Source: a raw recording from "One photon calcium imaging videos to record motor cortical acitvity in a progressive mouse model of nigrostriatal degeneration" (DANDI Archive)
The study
The authors repeatedly record primary motor cortex (M1) activity in MitoPark mice, which gradually lose nigrostriatal dopamine neurons, and in control mice at several ages, to ask how cortical activity and skilled movement change as striatal dopamine declines.

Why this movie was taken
It is one of many recordings in that collection and was not chosen for what it shows. MitoPark mouse ncb1899, 20-week age point, moves freely in a reach-to-grasp session; no reach times are given. GCaMP6f, delivered by AAV under CaMKII to excitatory neurons (listed as layer 5 intratelencephalic), brightens as calcium rises when a neuron fires. A head-mounted one-photon microscope views M1 from the side through a prism lens. Left: fluorescence with out-of-focus glow; any vessels look dark. Right: same field, local dF/F above each pixel's 25th percentile, field-wide changes removed, -0.4% (black) to +4.8% (white); active neurons are bright spots, but vessel edges can show with motion or width changes. Excerpt of 59.45 s from the session; 20 Hz raw frames averaged in sevens (0.35 s per frame). No motion or bleaching correction; scale not recorded; view may be rotated or mirrored.

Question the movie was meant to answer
Which places in the M1 field show calcium activity, when, and how does it vary over the minute?

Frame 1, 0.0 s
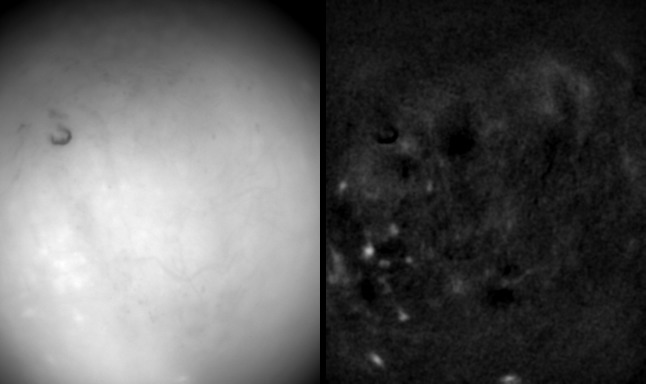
Excitatory neurons of primary motor cortex, probably mostly layer 5 intratelencephalic cells, are the elements here. They integrate thalamic and cortical input and project to other cortical areas and to striatum, where dopamine tunes how their signals shape movement. In MitoPark mice, dopamine neurons lose mitochondrial function and degenerate over weeks, so by 20 weeks striatal dopamine is expected to be low, though this recording does not measure it. Spikes open voltage-gated calcium channels, and GCaMP6f reports the calcium rise, decaying over several hundred milliseconds, so 0.35 s frames show bursts rather than single spikes. The minute ahead tests which cells fire, and whether together or separately, in a freely moving mouse.

At the start activity is sparse: about ten compact, soma-sized spots stand above their own baseline, mostly clustered where resting fluorescence is strong and patchy, with two more at the field's edge. The brightest is probably a neuron in or just after a burst. Most of the field is quiet, which could mean silent cells or cells poorly labelled or out of focus. Broad faint patches are probably blurred deeper cells or neuropil. The thin branching line follows a vessel in the fluorescence view, so it probably reflects slight motion or vessel width rather than firing.

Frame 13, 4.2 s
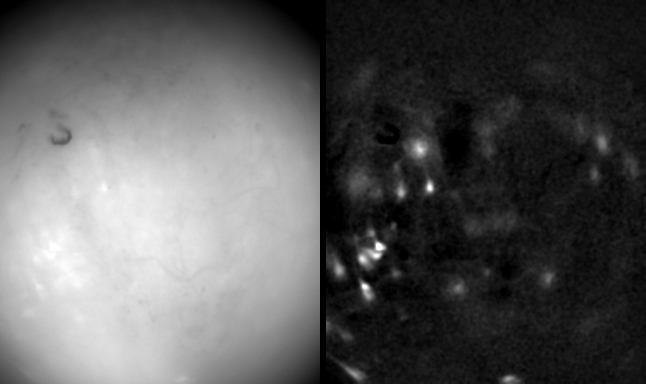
M1 neurons move from scattered firing to overlapping activity in a local group. One cell above the main cluster peaks near 1.0 s and fades by about 2.5 s, and a triangular soma below the cluster peaks near 1.8 s before it dims. From 2.1 s, several tightly packed cells in the cluster brighten step by step to 4.2 s, joined late by two sharp cells above them and by weaker spots across the field. One of those sharp cells had already flashed briefly at about 0.7 s, so it is firing again rather than for the first time. GCaMP6f rises much faster than this two-second climb, so these cells are probably firing repeatedly or at increasing rates, through shared input, local recurrent excitation or both. Movement could provide that drive, but behaviour is not shown.

Several active somata now reveal thin processes running roughly toward the top of the field, as expected for pyramidal cells with apical dendrites seen side-on through a prism. The vessels barely shift and neighbouring cells change at different times, so motion explains this poorly. The broader round glow near the top of the active group is probably an out-of-focus neuron.

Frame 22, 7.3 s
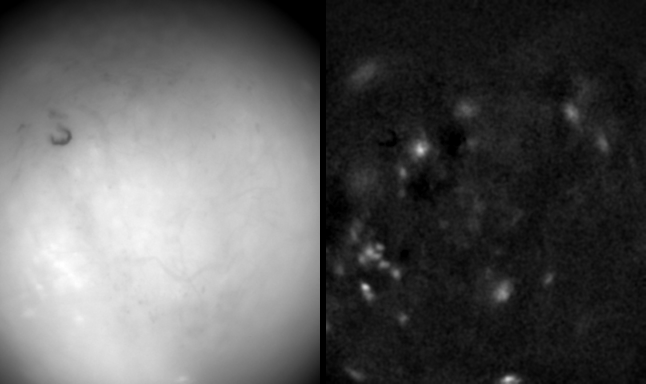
The local group of M1 neurons first recruits more members, then winds down while cells elsewhere take their turn. By 4.9 s a short chain of somata beside the cluster has joined in, along with a cell farther below and hazy signal above, probably dendrites and out-of-focus neuropil. From about 5.6 s most of the cluster dims gradually, still above baseline at 7.3 s. These signals take roughly 1.5–2 s to halve, longer than GCaMP6f needs after a few spikes, so firing may taper; slow clearance of calcium after strong bursts could look the same.

The cells do not keep one common time course. One of the two sharp cells above the cluster fades early, while the broad round one stays bright throughout. In the lower field, one cell fades by about 5.6 s, another farther across peaks near 5.9 s and fades, and a third rises from 6.3 to 7.3 s, as others appear near the upper and far sides. With vessels nearly still, this turnover favours changing sets of active neurons over tissue motion.

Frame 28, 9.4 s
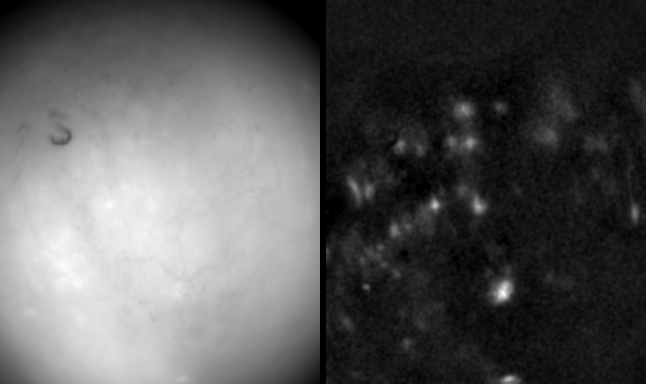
Activity in M1 shifts to a different set of excitatory neurons, handing over across about two seconds. The cluster's cells and the small cell below it keep fading, and the broad round source that had stayed bright falls away from about 8.4 s. Meanwhile a mid-field soma rises from 7.7 s to near its peak by 8.4–8.7 s, the lower-field cell strengthens and stays high, and cells between the cluster and mid-field brighten from 8.4 s, the nearest to mid-field most strongly at 9.4 s. The strongest of these also stand out in the raw fluorescence, so they are not products of the dF/F calculation.

These staggered onsets probably reflect changing input and local recurrent drive; their uneven order does not establish a wave. A patch that was below baseline at 7.3 s holds an active cell by 9.4 s, perhaps after a pause in its firing. At the far side, a newly active soma shows a long thin process toward the top, strengthening the apical-dendrite reading.

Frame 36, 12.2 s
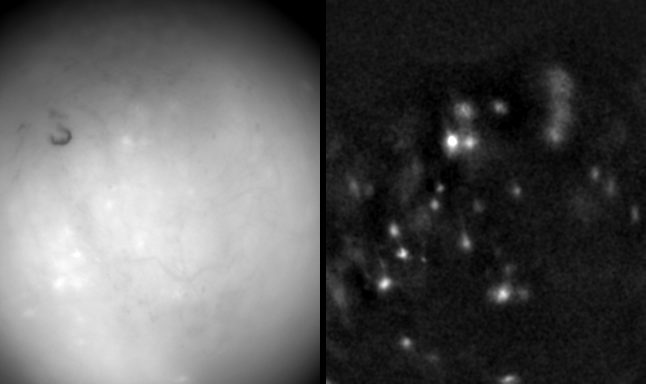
M1 activity turns over again, and the cluster region is re-engaged by a few sharp somata rather than as a broad group. The mid-field soma fades steadily, and its nearest partner toward the cluster peaks near 9.8 s, then declines. Three cells along the near edge of the cluster rise in turn: one by about 10 s, the others over the next second or so. All stay bright to 12.2 s, suggesting repeated firing. Their positions stayed dim during the earlier cluster episode, when neighbours a few cell widths away were bright, so this is a different set of neurons in the same neighbourhood.

Higher up, one of two adjacent somata climbs from about 10.8 s to become the brightest cell, also visible in the raw fluorescence, while its neighbour changes little. Shared motion would not easily separate them, so probably they receive different input. Other cells are briefer: one beyond mid-field peaks around 10.8–11.2 s, with a thin apical-like process, and is weak by 12.2 s.

The long hazy column that strengthens by 10.5 s is probably out-of-focus dendrite or neuropil. The lower-field cell remains active throughout.

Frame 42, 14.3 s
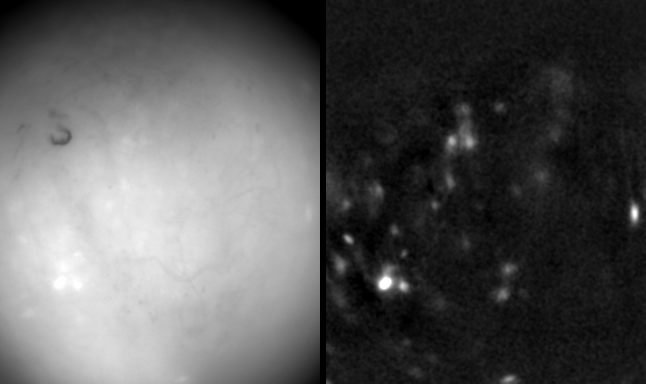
M1 activity narrows: most of the neurons active at 12.2 s wind down while a few fire harder. Of the three somata along the cluster's near edge, two fade steadily, but the lowest climbs to about 13.3 s and stays at the top of the display range, so it is probably still firing repeatedly. A soma beside it strengthens from about 13.6 s, and both stand out in the raw fluorescence. Their opposite course to cells just above argues for cell-specific drive over shared motion.

At the far edge, the soma that fired near 10 s and had weakened rises again from 12.9 s, to a much higher level, so the same neuron takes part twice. Thin processes running toward the top from it and from the bright cluster cell are clearest around 13.3–14.0 s, probably reflecting calcium entry into apical dendrites during firing.

In the upper pair, the brighter cell declines until its steadier neighbour matches it, again showing independent time courses. The lower-field cell finally weakens as the one just above it rises. The hazy column fades gradually, consistent with falling calcium in out-of-focus dendrites or neuropil.

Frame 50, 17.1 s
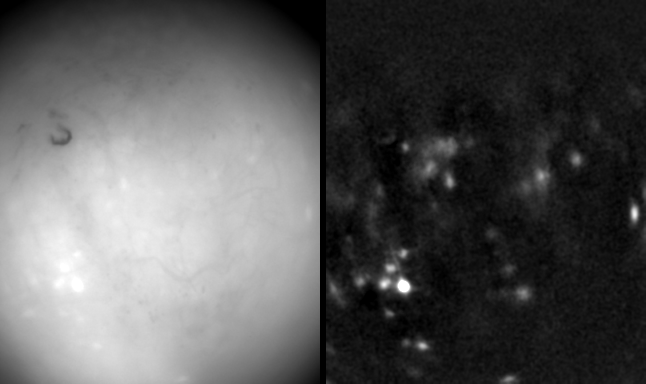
Activity passes between neighbouring M1 neurons rather than ending. In the cluster, the lowest near-edge cell declines from about 15.7 s, while the soma beside it becomes the brighter of the two by about 16.1 s and stays at the top of the display range, so its exact peak is hidden. Its climb over more than two seconds suggests continued or accelerating firing, and a thin process toward the top, probably its apical dendrite, is visible by 15.4 s. A small cell above it brightens by 15.7 s; it is one of the near-edge cells that had just faded. Two others become prominent only at 16.8–17.1 s.

The upper pair fades as a sharp soma below peaks near 15.7–16.1 s and a broader, probably out-of-focus source beside it grows. In the lower field, the earlier cell fades while its close neighbour rises. Such opposite changes fit cell-specific input, perhaps with local inhibition, which is not imaged. The faint vessel edge suggests slight motion, too little to explain them.

The far-edge soma stays bright, so probably keeps firing as others turn over.

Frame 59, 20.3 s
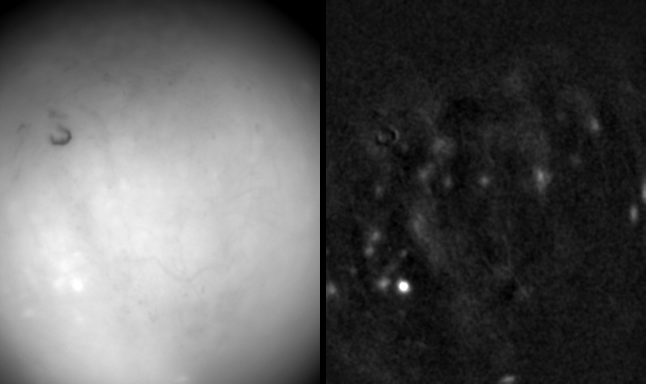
Much of the M1 population quiets together, the broadest wind-down so far, while a few neurons keep firing. Activity is still widespread at 17.5 s, then the upper group, the small cells above the cluster and the lower-field pair fade, mostly by 18.9 s. The sharp soma below the upper group follows more slowly and is nearly gone by 20.3 s, whereas a cell beyond mid-field dips, rebounds near 19.6 s and is still active. The separated declines could mean that a shared input weakens, perhaps as a movement or behavioural state ends, or that independent bursts finish close together; behaviour is not shown.

The brightest cluster cell stays high and sharp, dimming only slightly at the end, so it probably keeps firing; its sharpness argues against simple defocus. A soma beside the cluster rises by 19.2 s, joined by the one just above it at 20.3 s, and a far upper soma brightens around 18.9–19.6 s. The far-edge soma finally fades.

The oblique haze at 20.3 s could be deep neuropil, but vessel outlines sharpen in the same frame, so motion may contribute.

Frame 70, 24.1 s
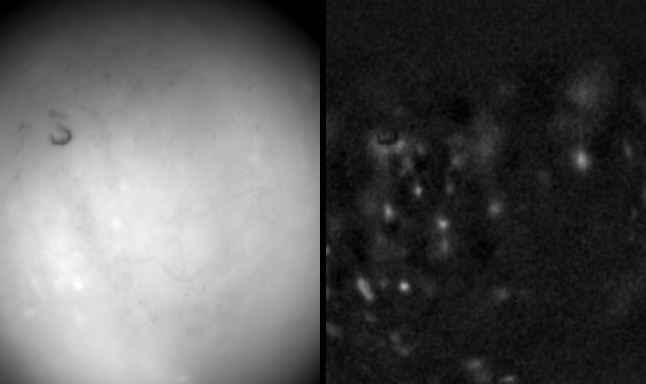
M1 stays quiet for about two more seconds, then recruits a largely new set of excitatory neurons. The brightest cluster cell declines steadily from 21.0 s, far slower than GCaMP6f decay alone, so its firing probably tapers. The soma up and to the side of it peaks around 21.0–21.7 s and is faint by 23.4 s, while an elongated source beside the cluster grows from 22.4 s.

Above the cluster, recruitment is staggered: one small soma lights briefly at 22.4 s, a neighbour by 23.4 s, and several more by 24.1 s, one also visible in the raw fluorescence. This may be a returning shared drive that engages cells at different times, or separate inputs arriving in turn. A far upper soma strengthens from about 22.4 s, with a thin process leading toward a broad glow that rises alongside it, perhaps its out-of-focus apical dendrite or another deep cell.

The oblique haze persists to about 22.7 s after the vessel outlines fade, favouring neuropil or deep dendrites over motion. The glow around the dark ring at 24.1 s also appears while the field is almost still, and the raw fluorescence there rises by about 1%, so it probably comes from neuropil or deep cells.

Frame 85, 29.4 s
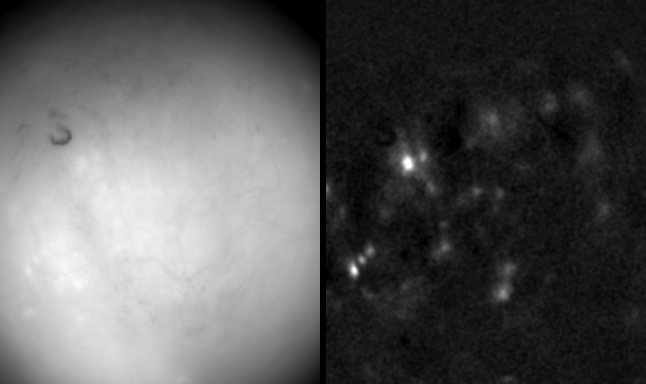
M1 activity comes in two local bouts separated by a deep lull, with different neurons leading each. The cells above the cluster that lit at 24.1 s mostly weaken by 25.2 s, then several compact somata near the dark ring brighten together at 25.9 s. These fade unevenly through 27.6 s, with a close pair lasting longest, and at about 27.3 s less of the field is active than at any moment so far. From 28.0 s another soma rises among them and is the field's brightest by 29.4 s, also visible in the raw fluorescence. It lies slightly apart from the earlier somata while cluster cells hold position, so it is probably a different neuron, perhaps excited by shared input to this neighbourhood.

The elongated source beside the cluster separates into a curved row, so it was probably several small cells or processes. A soma at its end strengthens by 26.6 s, dips at 28.7 s and rebounds alongside two neighbours, one of them lit since 27.6 s, suggesting renewed firing. The formerly brightest cluster cell fades out, as two sources farther across the lower field, the nearer visible from about 28.3 s, are clear by 29.4 s.

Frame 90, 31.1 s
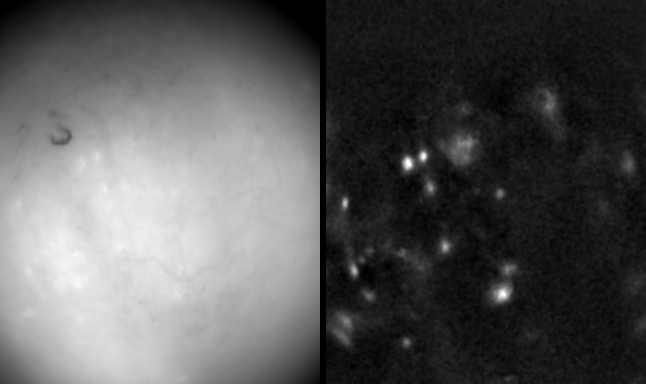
M1 enters a widely distributed phase of firing, with neurons in separate neighbourhoods active together but peaking at different times. The bright soma near the dark ring stays at its peak to about 30.1 s, then eases, while its close neighbour rises steadily and stands out sharply by 31.1 s. These opposite courses suggest partly separate input to adjacent cells. Faint streaks running from this pair toward the top fade by 31.1 s, consistent with calcium falling in apical dendrites or nearby neuropil.

A mid-field soma, nearer the cluster than the one that led the handover at 8–9 s and so a different neuron, peaks around 30.1–30.4 s, and a small cell beyond it crests at about the same time. The larger lower-field cell climbs throughout, probably through sustained or accelerating firing, while its partner changes little. The row beside the cluster winds down as a soma near the field's edge switches on at 30.1 s and persists.

A broad, mottled source above the mid-field grows from 30.1 s while the haze above it fades. It is probably deep cells or neuropil, since sharp somata nearby hold position.

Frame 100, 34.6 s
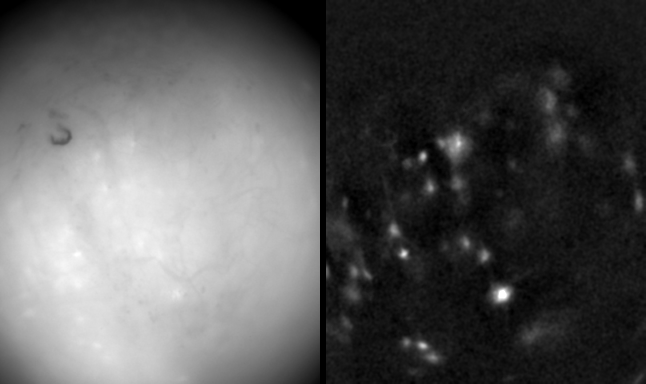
M1 stays in its distributed phase, but most neurons take short, staggered turns around one persistently active cell. The large lower-field soma strengthens until about 33.6 s, holds to 34.6 s and stays the brightest, also in raw fluorescence, as its partner fades. It is probably firing repeatedly through changes in local input that silence its neighbour.

In the pair near the dark ring, the second cell peaks around 31.8–32.5 s and then declines, following the first. The mid-field soma fades as two nearby cells alternate: one peaks near 32.5 s, dips and rebounds at 34.6 s, while the other crests at 33.6–33.9 s. Between mid-field and the cluster, a compact soma is strong from 32.9 to 33.9 s, then eases as one just above it switches on with a thin, apical-like process. Both are among the near-edge cluster cells that fired between 10 and 13 s, so neurons rejoin in a different order and company.

A hazy column below the broad upper source appears by 31.8 s, before the soma at its base peaks, so it is probably not that cell's dendrite alone. Cluster-edge cells weaken as a group below them is recruited from 33.6 s.

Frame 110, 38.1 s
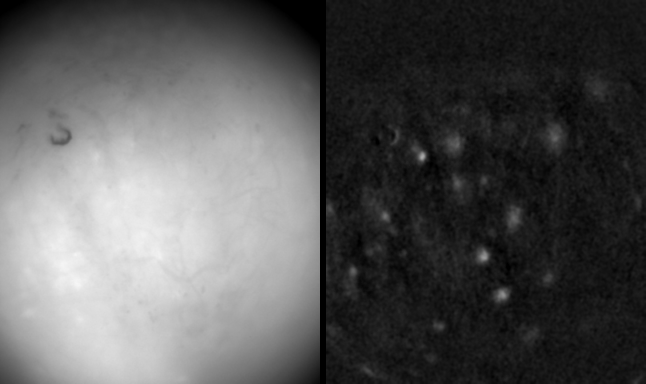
M1's distributed firing phase winds down across most of the field, after a last short bout in a few cells. The large lower-field soma declines steadily from 34.6 s, halving in roughly 2.5 s, and barely stands out in the raw fluorescence by 38.1 s. This fall is slower than GCaMP6f decay alone, so its firing probably tapers, unless this cell clears calcium slowly. The second soma of the pair near the dark ring instead rebounds to full brightness by 35.3 s, stays high to about 36.4 s, then weakens. A short chain between it and the cluster strengthens over 35.7–36.4 s before fading.

The group below the cluster and the broad upper sources also fade, at different rates, so cells keep their own time courses whether or not a shared drive is weakening. Not all follow: the soma just above the lower-field cell stays active, and a diffuse source near mid-field, probably a deeper neuron, grows slowly through 38.1 s.

The crescent at the dark ring indicates slight motion, which may soften the last frame, but most declines began earlier.

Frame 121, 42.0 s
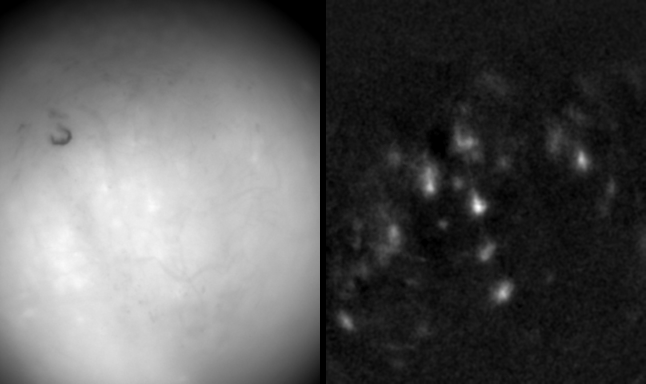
M1 moves from the wind-down into a new bout, passing activity between neighbouring cells before a partly different set fires together. Between the dark ring and mid-field, one soma strengthens from 38.8 s, holds to about 40.6 s and fades, while its close neighbour appears by 39.5 s and climbs to become the brightest cell at 42.0 s. That neighbour is the mid-field soma that led the handover near 9 s, firing again after long quiet. Toward the far upper side, a broad source similarly peaks around 38.8–39.9 s, then declines as a sharp soma beside it rises from 40.6 s. These overlapping handovers probably reflect staggered input to adjacent neurons.

In the lower field, the soma just above the large cell peaks near 39.9 s and weakens, while the large cell fades, then rebounds from 41.3 s. Both look slightly shifted and elongated at 42.0 s; the rest of the field stays nearly still, so overlapping neighbours are the likelier cause.

From 41.3 s, an elongated source below the dark ring, a broad one above it and cluster-side cells join in, perhaps through renewed shared drive. The strongest also stand out in raw fluorescence. The adjacent dark patch is a true dip in local fluorescence, probably reduced neuropil signal.

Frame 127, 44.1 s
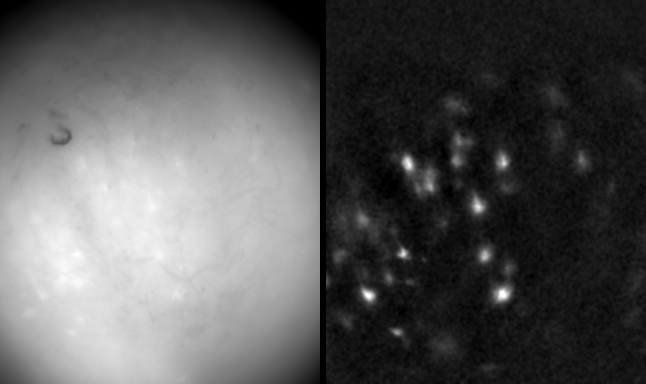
The bout in M1 widens into the cluster, where sharply focused excitatory neurons join cells already firing. One cluster-side soma climbs from about 42.7 s and another from 43.0 s, and a third appears at 43.7 s. All three persist to 44.1 s and show in raw fluorescence, while a soma lower at the cluster's edge fades. These opposite changes favour selective recruitment over shared motion. Thin processes toward the top from the first two are probably apical dendrites.

Across the field, the brightest soma holds to about 43.0 s and then eases, as does its apical-like process, while the large lower-field cell strengthens and stays high, probably firing repeatedly. The elongated source below the dark ring resolves into several parts by 43.4 s, so it was probably overlapping cells or dendrites; a compact soma beside it then rises quickly.

A brief sideways streak in the cluster, clearest around 43.0 s, may be a neurite, but slight motion of a vessel edge remains possible.

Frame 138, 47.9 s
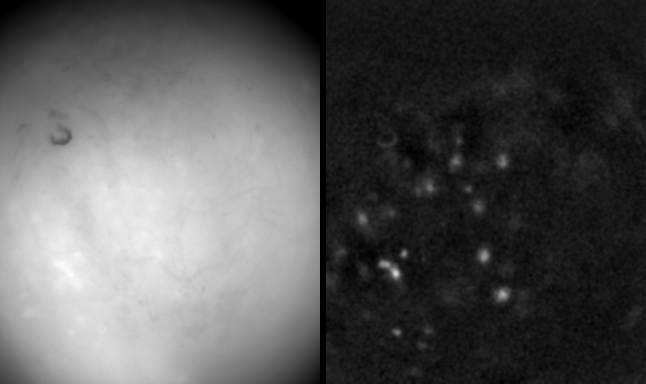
The bout in M1 peaks and then winds down across the field, while two adjacent cluster sources fire late. From 44.1 to 45.5 s the handovers continue. The compact soma near the dark ring and the lowest bright cluster soma fade, as a close pair below the ring, a small sharp cluster soma and a cell low in the field strengthen, the last joined by a neighbour at 45.5 s.

From 46.2 s most of these neurons decline, including the large lower-field soma, over about two seconds. That soma falls at nearly the same pace as it did after 34.6 s, so the slow decline may partly reflect how this cell clears calcium, as well as tapering firing. Against this trend, the two touching cluster sources, inconspicuous at 45.5 s, are bright by 46.2 s and stay high to 47.2 s, also in raw fluorescence. They occupy the same places as two members of the chain that fired together at 4.9 s, and one of them lit without the other at 38.8 s, so they are probably two neighbouring neurons that sometimes share input.

The dark patch above them at 46.5 s lies among brighter sources and its own fluorescence is not reduced, so it mostly reflects the local subtraction. The ring's outline at 47.2–47.9 s indicates slight motion, but the surviving somata hold position.

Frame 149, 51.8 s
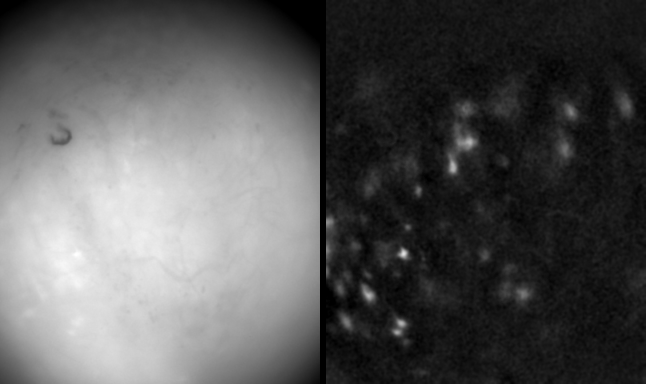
M1 finishes one bout and starts another within about two seconds, with a largely changed set of excitatory neurons. The two touching cluster sources fade steadily to 50.4 s, while the soma just above the large lower-field cell outlasts them, peaking near 48.6–49.3 s before declining. Activity is lowest around 49.3–49.7 s.

By 50.4 s several somata above mid-field and one toward the far upper side are active together, and two more far upper somata follow by 51.8 s. Cluster-side cells brighten mainly from 51.1 s. This order could mean shared drive reaching neighbourhoods at different times, or separate inputs to each. The small sharp cluster soma, nearly silent at 50.4 s, returns at the same position to become very bright at 51.8 s, also in raw fluorescence, so at least one neuron serves both bouts, as it did several earlier ones.

The large lower-field cell weakens as its side neighbour rises, again favouring separate inputs. Curved haze below the dark ring peaks around 50.4–51.1 s, probably deep dendrites or neuropil; the ring stays steady meanwhile, making motion less likely.

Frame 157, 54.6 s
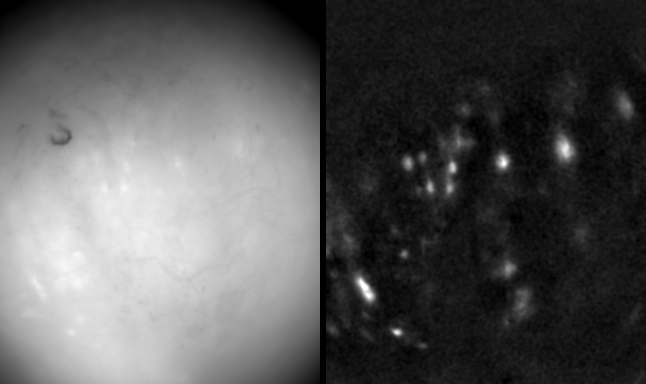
M1's bout continues by changing members: the broad upper group winds down while a compact set of neurons is recruited late below it. The branched upper sources fade from about 52.8 s, but the soma at their base peaks around 53.2–53.9 s and stays active. Near the dark ring, several small somata that were inconspicuous at 53.5 s appear together by 54.2 s and strengthen by 54.6 s, some also visible in raw fluorescence. Two of them hold the positions of the pair that exchanged activity at 30–32 s. Now they rise together, so a shared input, perhaps with local recurrent excitation, is more likely here than fixed mutual suppression.

Other neurons build more slowly. The soma between this group and the far upper side climbs from 52.8 s, and one far upper cell brightens from 53.5 s after its partner fades, so probably they fire repeatedly under partly separate drive. In the cluster, the small sharp soma declines as an elongated source brightens and lengthens, probably adjacent cells or a soma with its proximal dendrite. The faint ring outline indicates slight motion, but the persisting somata hold position.

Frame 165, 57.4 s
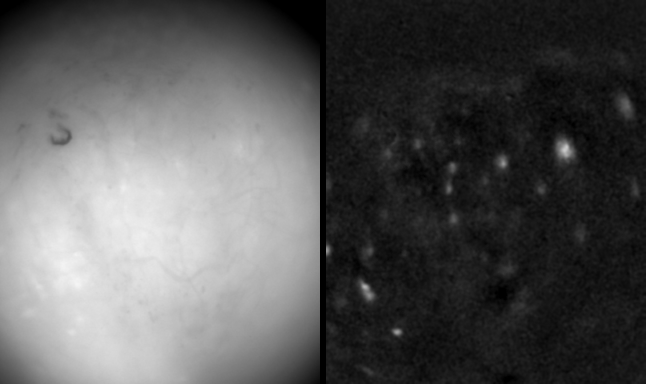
M1's latest bout ends as a broad wind-down, with neurons near the dark ring switching off at different rates. The group crests at 54.9 s. Its cells nearest the ring lose most of their signal by 55.6 s, fast enough to be mainly GCaMP6f decay after a short burst. The vertically aligned pair beside them fades over more than two seconds, so those cells probably keep firing at a falling rate. The elongated cluster source, a sharp soma well below it (not the small sharp one that declined earlier) and the lower-field sources also weaken, perhaps as shared drive declines.

The brighter far upper soma dips near 56 s and recovers by 56.7 s, so it probably continues to fire under separate input. Weak recruitment persists: a cluster-side soma appears by 56.3–57.0 s, and another below the fading pair at 57.4 s. As the elongated source dims it shows two lobes, favouring adjacent cells. The dark patch in the lower field lies exactly where the large soma had been so active, and its fluorescence is about 0.8% below that site's own lower-quartile level. It is therefore probably that neuron falling silent, rather than a vessel changing width.

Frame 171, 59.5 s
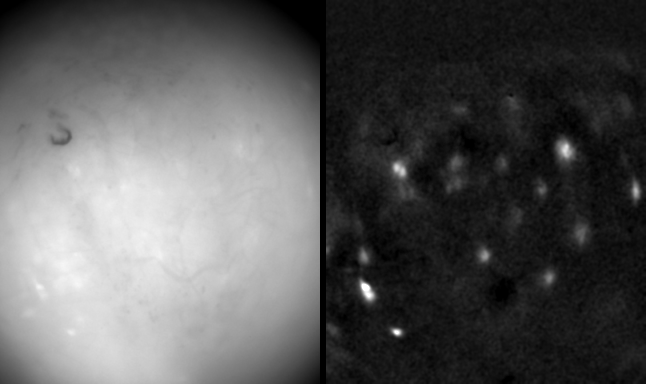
M1 does not settle after the last wind-down: a new distributed bout begins within about a second, recalling some neurons and adding others. The elongated cluster source rebounds from 57.7 s and is very bright by 58.8 s, followed by the sharp soma below it. The soma above strengthens by 58.4 s with a thin process toward the top, probably its apical dendrite. The soma just above the large lower-field cell's dark site climbs over the same second, and cells farther across join, one at the far edge only by 59.1–59.5 s, which had also flashed near 55.6 s.

Below the dark ring, haze rises at 58.1–58.4 s before a compact two-lobed source emerges, also visible in raw fluorescence. Deeper neurons or neuropil probably become active first, then one or two focused cells. The ring's edge indicates slight motion, but the somata hold position.

The minute thus shows recurring bouts with partly shared, changing membership, although well-separated cells align in time no better than independent cells would. Without behaviour or a matched control, this pattern cannot be attributed to dopamine loss.

